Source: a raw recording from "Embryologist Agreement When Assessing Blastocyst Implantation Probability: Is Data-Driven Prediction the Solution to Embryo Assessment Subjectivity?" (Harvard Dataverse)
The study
Videos of human IVF embryos were graded for implantation probability by embryologists and by a model, and three embryologists gave morphology scores. The publication asks how far such assessments agree. There are no treatment or control groups.

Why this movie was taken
It is one recording of the collection, not chosen for what it shows, and may be uneventful. It films one living human embryo in a round culture microwell of a time-lapse incubator (EmbryoScope-type, inferred from the image layout). Grey is label-free transmitted light at one focal plane, with no fluorescent marker; the large ring is the wall of the well. There are 466 frames, about 15.0 min apart (slightly uneven), from 0.7 h to 116.9 h on the instrument's clock; frame 100 = 25.5 h, 200 = 50.4 h, 300 = 75.4 h, 400 = 100.4 h. Clock zero is not stated (inferred: insemination). No stimulus or treatment is recorded; insemination method, culture conditions, pixel size, and this embryo's grade and outcome are not given. It was made from a compressed MP4, shrunk from 500 to 360 px, with one fixed linear contrast and no registration; corner labels are blanked. Abrupt whole-field changes of position, focus or brightness are probably from the instrument or dish handling.

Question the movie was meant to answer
How do the appearance and organisation of this embryo change over the recording, if at all, and when?

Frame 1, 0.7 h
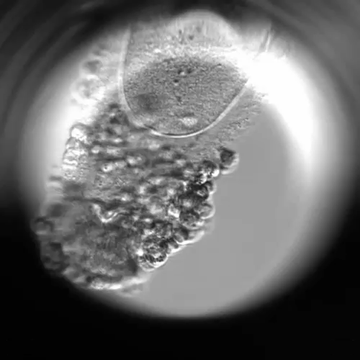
The system is a human egg at the very start of development, still carrying part of its follicular cell coat. The large, finely granular cell is a single undivided oocyte or zygote. A bright rim marks its surface, and the textured band outside is probably the zona pellucida, the glycoprotein shell that binds sperm and later holds the blastomeres together. Rounded, refractile cells clustered against one side are residual cumulus-corona cells, which nourished the oocyte in the follicle.

Normally, sperm entry triggers calcium oscillations, completion of meiosis II and extrusion of a second polar body. Two pronuclei then form and break down before first cleavage at around a day. Maternal RNA and protein drive the early divisions; embryonic genome activation at about the 4–8-cell stage supports compaction and blastocyst formation by days 5–6. The recording asks whether and when this embryo passes through those stages.

At 0.7 h I see no cleavage furrow, convincing pronuclei or identifiable polar body, so fertilization cannot be confirmed. The central dark specks and the pale granular patch near the cell edge are probably inclusions, though their identity is uncertain. The attached cumulus and glare at the well wall hide part of the egg, so absent structures may simply be concealed.

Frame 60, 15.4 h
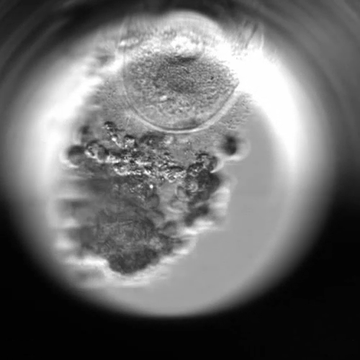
The egg is still one cell, but its surface and cytoplasm have reorganised in ways that fit activation by a sperm without proving it. The rim now resolves into two contours, so the egg has probably drawn back from its zona and opened a perivitelline space. A small lens-shaped body sits at the edge facing the cumulus from about 5.7 h. It could be a polar body, but its number and origin are unclear. The ooplasm becomes coarser, and the early central specks are no longer recognisable by 15.4 h, suggesting organelle redistribution. Pronuclei would be expected by now after normal fertilization. A pale, granular, rounded body about a quarter of the egg's width does take shape beside the glare from about 11.7 h, the right size for a pronucleus, with a dark lens beneath it. The glare blurs its outline, though, and I cannot count two.

The cumulus mass pulls inward, most quickly before 3.2 h, and its refractile cells then gather into a narrower band. Cell contraction, migration or matrix loss could explain this. So much cumulus suggests conventional IVF, since eggs are usually stripped for ICSI.

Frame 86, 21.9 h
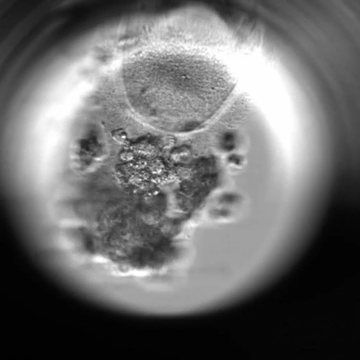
The egg remains one cell, but its cytoplasm reorganises late in the interval, as expected of a zygote approaching first mitosis. The coarse, pitted ooplasm becomes finer from about 19.7 h, and a paler, smoother zone is distinct by 20.9 h on the side facing the cumulus. Between 20.9 and 21.9 h the pale granular patch near the glare, and the dark lens beneath it, disappear. Pronuclear breakdown could do this, and in other human zygotes it often comes at about this age, but I never saw clear pronuclei. The outline beside the patch shifts at the same time, so rotation or refraction could also explain it. The possible polar body remains, and there is no furrow.

The cumulus cells slowly sort into separate clumps. Their refractile band rounds into a compact cluster, strands to its neighbours thin, and small groups become isolated on both flanks. Cell adhesion and contraction, with loss of the hyaluronan-rich matrix, are probably responsible.

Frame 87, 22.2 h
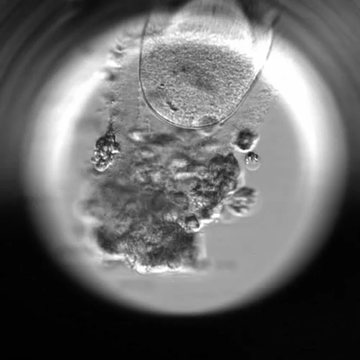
The egg is still a single cell, and probably no biological step happened in this quarter hour. The egg, cumulus and well all shift together while different cells come into focus, so the instrument has moved and refocused.

The new plane does clarify the anatomy. The egg's edge is now a thin, closely paired contour inside the stippled zona, so any perivitelline space here is narrow. The lens-shaped body persists just inside that edge, which keeps a polar body possible but unproven. A small dark, irregular inclusion lies in the nearby cortex. No pronuclei or furrow are visible. The ooplasm looks coarsely granular throughout, so the finer texture and smooth zone I described by 21.9 h may have reflected focal depth rather than preparation for mitosis.

Among the isolated cumulus cells, one is a clear sphere with granules crowded to one side. Luteinising cells store lipid, but blebbing or degeneration could look similar.

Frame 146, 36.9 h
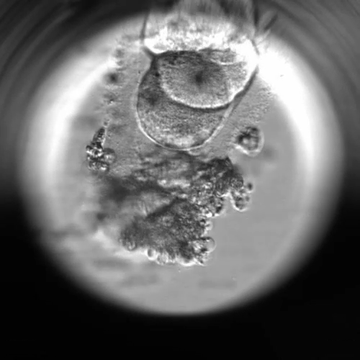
The embryo goes through its first cleavage and at least part of its second in this interval. A furrow indents the egg's flank beside the glare at 23.7 h. By 23.9 h a complete boundary separates a rounded cell facing the cumulus from a second, convex cell mostly hidden by the well wall. An actomyosin ring has pinched the egg in two after mitosis. This comes about two and a half hours after the pale granular patch disappeared. In other human embryos pronuclear breakdown precedes two cells by about that long (PMC4074839), which strengthens my reading of the patch, although I never counted two pronuclei.

The visible blastomere then stays whole for about twelve and a half hours. At 35.7 h the hidden sister suddenly bulges toward it, probably rounding for mitosis or already dividing. Between 36.4 and 36.9 h a sharp curved boundary crosses the visible blastomere, leaving two large, overlapping granular cells with an indentation where they meet. I count at least three cells, and four would be usual soon: in other embryos the second cleavages fall at about 37–40 h (PMC4074839). The dark central smudge persists in place through this division, so it is probably an overlying cumulus cell rather than a nucleus.

The cumulus mass gradually divides into lobes edged with rounded cells, suggesting loosening adhesion or blebbing.

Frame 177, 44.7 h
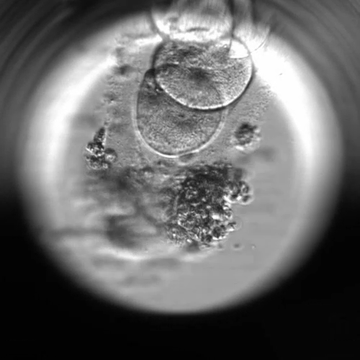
The two visible daughters of the second cleavage finish separating early in this interval, then hold. At 36.9 h a nearly straight flank still bridged them; by about 39.4 h each has its own rounded outline, with a notch between. Cortical actomyosin tension typically rounds sister cells after cytokinesis. The edge of one cell shows through the other, so they overlap in depth. The descendants of the other first blastomere stay hidden in the glare, so the embryo has at least three cells and probably four.

No further furrow appears in the visible cells by 44.7 h, which is reasonable if the third cycle takes about half a day, as the second did. The small lens lies outside the cell edge, strengthening a polar-body reading. Granules become clearer in the cleft from 43.4 h, possibly fragments.

The cumulus draws together into a dense, refractile cluster, mostly between 40.7 and 43.4 h, while its other lobe blurs and thins. Contraction after loss of attachment is likely. The isolated clear cell collapses into an irregular granular clump, perhaps dying.

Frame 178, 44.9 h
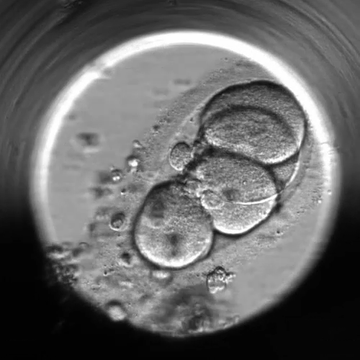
The embryo probably did not divide in this quarter hour. Handling has turned it and removed most of its cumulus, exposing cells that were hidden. Egg, well and cumulus all change abruptly, and only scattered cells and a clump at the well edge remain, which fits dish handling and perhaps deliberate stripping rather than cell migration.

I now count about four large granular blastomeres: two overlapping at one end, one in the middle and one at the far end, beside the cumulus debris. A bright arc crossing the middle cell is probably the edge of one lying behind it. Both first blastomeres have therefore probably divided, one of them out of sight behind the glare. Four cells would be usual at this age. The debris-end cell is about three-quarters as wide as the blastomere seen before the second cleavage, close to what halving its volume would give.

The blastomeres lie almost in a row within an elongated, stippled zona, with unequal sizes. A small granular sphere and vesicles in the clefts are probably cytoplasmic fragments, though the sphere could be a polar body. Dark smudges in two cells are not convincing nuclei.

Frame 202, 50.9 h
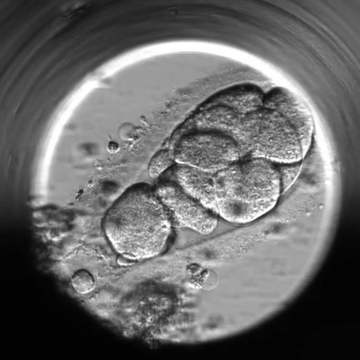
The embryo enters its third round of cleavage, going from about four blastomeres to seven or eight, almost all within two hours. Around 46.9–47.9 h the cells flatten against one another and the zona. By 48.9 h the middle blastomere has rounded up, probably as its cortex stiffens for mitosis, and a far-end cell is indented; at 49.2 h that cell is split. Between 50.2 and 50.4 h the blastomere nearest the cumulus debris also divides. Its diameter drops by about a fifth in one step, just what halving its volume would give, and a new cell appears between it and the middle one. The middle blastomere is partitioned by 50.9 h.

The round is therefore nearly synchronous, about thirteen hours after the second cleavages. In other human embryos the fifth cell appears at about 49–52 h (PMC7365527, PMC4074839), so the pace is ordinary. The new cell beside the debris-end one turns irregular and lobed by 50.9 h, probably because its cortex is still soft after cytokinesis. Overlap and fragments leave the exact count uncertain. The tight packing is probably confinement rather than compaction.

Loose cumulus cells swell clear blisters, consistent with blebbing or death.

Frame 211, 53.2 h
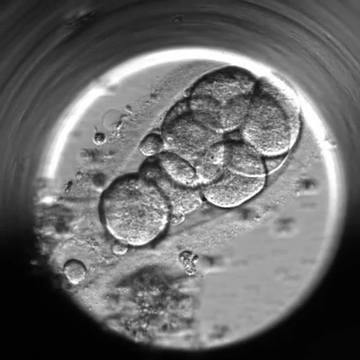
The embryo settles after its burst of cleavage, and its daughter blastomeres round up into clearer spheres. A flattened middle daughter swells into a broad, rounded body between 50.9 and 51.7 h, which could be recovery after cytokinesis or a shift in depth. From about 52.4 h curved boundaries cross its lower part, and by 53.2 h they outline smaller lobes. I see no complete furrow, so overlapping cells are a likelier explanation than another division.

At the far end, irregular lobes become smooth, overlapping cells and a gap opens between them, as expected when cortical tension recovers after division. This supports the view that the earlier packing was not compaction. The newly divided cell nearest the cumulus debris loses its angles by about 52.2 h, and its irregular sister still lies in the cleft beside it.

The small body on the embryo's flank rounds into a sphere, and vesicles bulge beside the debris-end cell, probably cytoplasmic fragments. I estimate about eight blastomeres plus fragments, but overlap prevents a firm count and nuclei remain unresolved.

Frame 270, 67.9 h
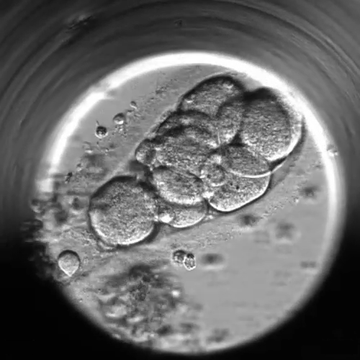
The embryo mostly pauses between divisions. I can follow no clear new cleavage over almost fifteen hours, and the count stays near eight large bodies plus fragments. The broad middle blastomere persists, with a small sphere in the cleft beside it, so the boundaries across it at 53.2 h were overlap or fragmentation. A long interphase is common around the eight-cell stage, when the embryonic genome takes over from maternal RNA, though these frames cannot show transcription.

By 55.7 h the irregular sister of the debris-end cell has filled out into a smooth, rounded blastomere. The main cluster then packs slowly, and by 67.9 h its flank sphere is pressed against it. Increasing adhesion or confinement by the zona could do this, but outlines remain distinct, so this is not compaction.

The large cell at the debris end has stayed whole since it divided at 50.4 h. It is pausing with the rest of the embryo rather than lagging behind it, and it joins the cluster only narrowly by 67.9 h.

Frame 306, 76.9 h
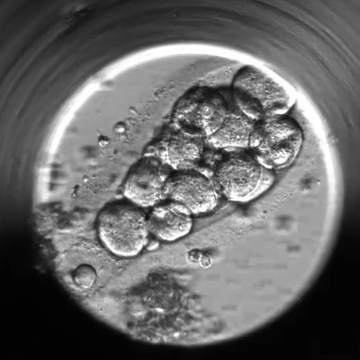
The embryo leaves its long pause and enters its fourth round of cleavage, fastest between 70.9 and 72.4 h. The large cell at the debris end first elongates, then between 71.4 and 71.6 h is abruptly smaller, with a new rounded cell beside it. The remaining cell's diameter falls by about a fifth, as halving its volume would give. Its cycle lasted about 21 h from its previous division at 50.4 h, far longer than the half-day cycles before. The large far-end blastomere is replaced by two bodies within the next hour, so the debris-end cell keeps pace with the embryo. One far-end body is smooth; the other is irregular and lobed at first, then rounds up by 73.9 h, probably as its cortex recovers after cytokinesis.

Smaller, overlapping cells emerge in the middle by 75.4 h, and the angular one near the debris end probably divides by 76.9 h. I estimate eleven or twelve cells plus fragments. Their rounded outlines and deep clefts show that compaction has not begun; in human embryos, E-cadherin-dependent adhesion usually flattens such cells on day 4.

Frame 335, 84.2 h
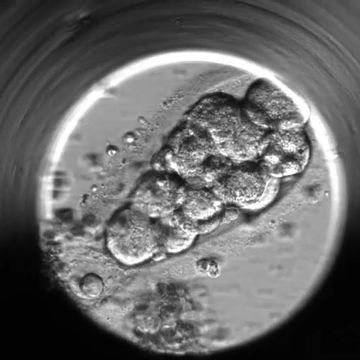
The embryo begins compaction late in this interval, with blastomeres spreading against one another rather than standing as separate spheres. Until about 81.7 h they keep distinct, rounded outlines, and I see no clear division. At 79.2 h the embryo shifts and refocuses for a single frame, so small changes in roundness just afterwards are not evidence of mitosis. From 82.9 h boundaries fade, and by 84.2 h two neighbouring cells share a nearly continuous outer contour, with the seam between them almost lost. Nearby granules and well edges stay sharp, so defocus alone is unlikely. E-cadherin adhesion and cortical actomyosin contraction probably drive this, as known from other embryos; fused-looking outlines need not mean fused cells.

The change is patchy: large cells at both ends still bulge with clear notches, and fragments persist in the central cleft. Toward the debris end, one middle blastomere gives way to smaller lobes and a little sphere on the flank, suggesting cleavage or fragmentation. Overlap now prevents a reliable count.

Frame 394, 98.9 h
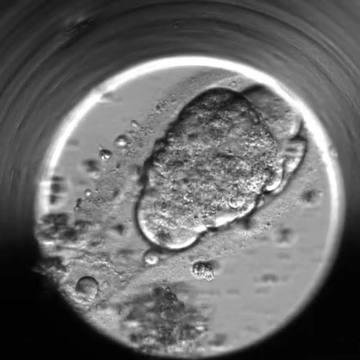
The embryo completes most of its compaction and becomes a morula, though not in one smooth sweep. The far and middle blastomeres merge outlines first, by 86.7 h, and most of the row follows by 89.2 h. The debris-end cell then pulls away, standing as a separate oval across a cleft at 91.7 h while grooves reappear in the mass. It is broadly attached again by 93.9 h and absorbed into the contour by 96.4 h. Adhesion and cortical contraction probably competed with mitotic rounding here, but I see no clear division.

By 98.9 h the mass has shortened into a smoother ovoid, drawn in from both ends. It leaves a paler, rounded body at the far end and smaller ones along the flank, probably excluded blastomeres and fragments; other human embryos exclude some cells this way. The far-end body had looked joined to the mass, so its incorporation was incomplete or reversible. No blastocoel is visible yet.

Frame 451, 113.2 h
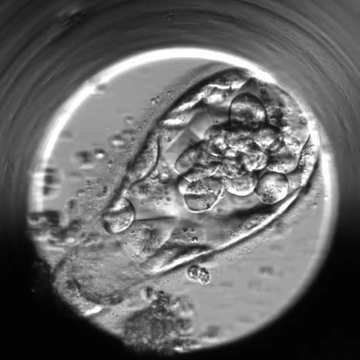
The embryo passes from morula to blastocyst: cavities open, join and expand, stretching its outer cells into a thin epithelium. Clear space appears at the far end by 101.2 h and swells into partitioned, fluid-filled pockets by 103.7 h, while boundaries return within the mass. The far-end body I called excluded has probably joined the wall. Filling is not steady: the main far-end pocket is wide at 105.4 h, nearly empty at 105.7 h, partly refilled by 106.4 h, and lost again by 108.4 h. Fluid may leak out or move inward while junctions are still sealing. A second clear bulge pushes from the debris end by 108.4 h and carries the later expansion. By 113.2 h broad lumen separates flattened peripheral cells, probably trophectoderm, from a central clump. In other embryos, Na⁺/K⁺-ATPase pumps ions inward, water follows, and tight junctions hold the pressure.

The clump could contain the inner cell mass, but its cells are loose and rounded, so some may be unincorporated blastomeres or fragments. The thin-walled debris-end lobe reaches the well edge over the old cumulus remnants. It may be filling space compaction left in the elongated zona, or herniating through a gap; I cannot see a zona breach clearly enough to call hatching.

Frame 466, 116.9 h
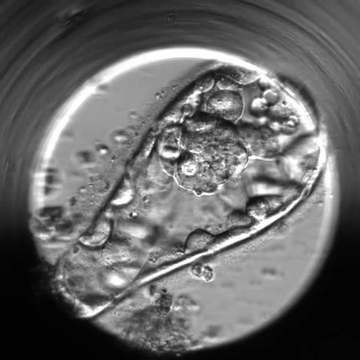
The blastocyst partly collapses and recovers, and its inner cells then draw into a coherent mass, which strengthens the case for an inner cell mass. Between 113.7 and 113.9 h the debris-end lobe abruptly empties, leaving a row of rounded cells where its thin wall had been. It is cavitated again by 114.4 h and back at the well edge by 115.2 h. Such collapse and re-expansion is known in other blastocysts, where its mechanism is unsettled (PMC10546075); failed junctions or wall contraction, then renewed fluid pumping, could explain it. Herniation remains possible, and I still see no definite zona breach.

The loose spheres still stand apart at 115.2 h, gather under a shared contour by 116.2 h, and are almost seamless by 116.9 h. Adhesion and cortical contraction probably drive this second compaction, though lineage identity needs markers. One rounded cell beside the clump instead spreads onto the wall by about 115.2 h, so my suspicion that such cells were unincorporated was partly wrong. Small spheres collect at the far end, probably excluded fragments or blebs. Some wall cells bulge inward at 116.9 h, perhaps rounding for mitosis. The recording ends with a cavitated blastocyst; implantation cannot be judged.

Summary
A human egg in cumulus became a cavitated blastocyst, running first on maternal stores, then, as known from other work, on its own genome. A pale granular patch, probably pronuclear, vanished at about 21 h, and first cleavage followed at 23.7–23.9 h, partly hidden by glare. The visible blastomere divided again at 36.4–36.9 h. Handling at 44.9 h removed most cumulus and revealed about four blastomeres. A nearly synchronous third round ran at 49–51 h, then cleavage paused until about 71 h and resumed to roughly eleven or twelve cells by 76.9 h. Blastomeres began flattening together at 82.9–84.2 h and formed a morula by 98.9 h, probably through E-cadherin adhesion and cortical actomyosin tension. Fluid spaces appeared from 101.2 h, emptied and refilled, then expanded from the debris end after about 108 h, probably through ion pumping behind tight junctions. By 116.9 h flattened wall cells, probably trophectoderm, enclosed a rounded clump, probably including inner cell mass. Cumulus cells meanwhile retracted, blebbed and partly disintegrated.

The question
The movie answers this largely: the sequence and most division times are clear, exact cell numbers less so. One cell (0.7 h) becomes two (23.9 h), at least three (36.9 h), about four (44.9 h) and seven or eight (50.9 h). Boundaries fade at 84.2 h, a morula stands at 98.9 h, and lumen separates wall from inner clump at 113.2 and 116.9 h. Before 44.9 h cumulus and glare hid part of the embryo, so division of the other first blastomere was not seen directly. Overlap in one focal plane blurs later counts. Two pronuclei were never counted, so fertilization is inferred. Lineage identity, hatching and implantation potential cannot be judged, nor can agreement between graders.

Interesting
The embryo developed in an elongated zona, its blastomeres almost in a row at 44.9 h. The egg's straight flank at 0.7 h suggests this shape may predate cleavage. Fewer cell contacts could explain the patchy compaction, including the debris-end cell that stood apart at 91.7 h and rejoined by 96.4 h. I am confident of the shape, not the effect. Contact maps from focal stacks, compared with round-zona embryos, would test it.

The cavity emptied and refilled more than once: a far-end pocket collapsed at 105.7 h and again by 108.4 h, and the debris-end lobe emptied within a quarter hour at 113.9 h and was back at the well edge by 115.2 h. The events are clear, their cause speculative: leaky junctions, wall contraction or fluid shifting between pockets. Blastocyst collapse has been associated with lower rates of euploidy and pregnancy (PMC10546075), but says little about one embryo. Junction staining and fluid-tracer imaging in donated embryos could separate these causes.

Loose inner spheres joined into one clump at 115.2–116.9 h, while one cell spread onto the wall. Late sorting of inner and outer cells is possible, with moderate confidence. NANOG, GATA6 and CDX2 staining with three-dimensional tracking would identify them.

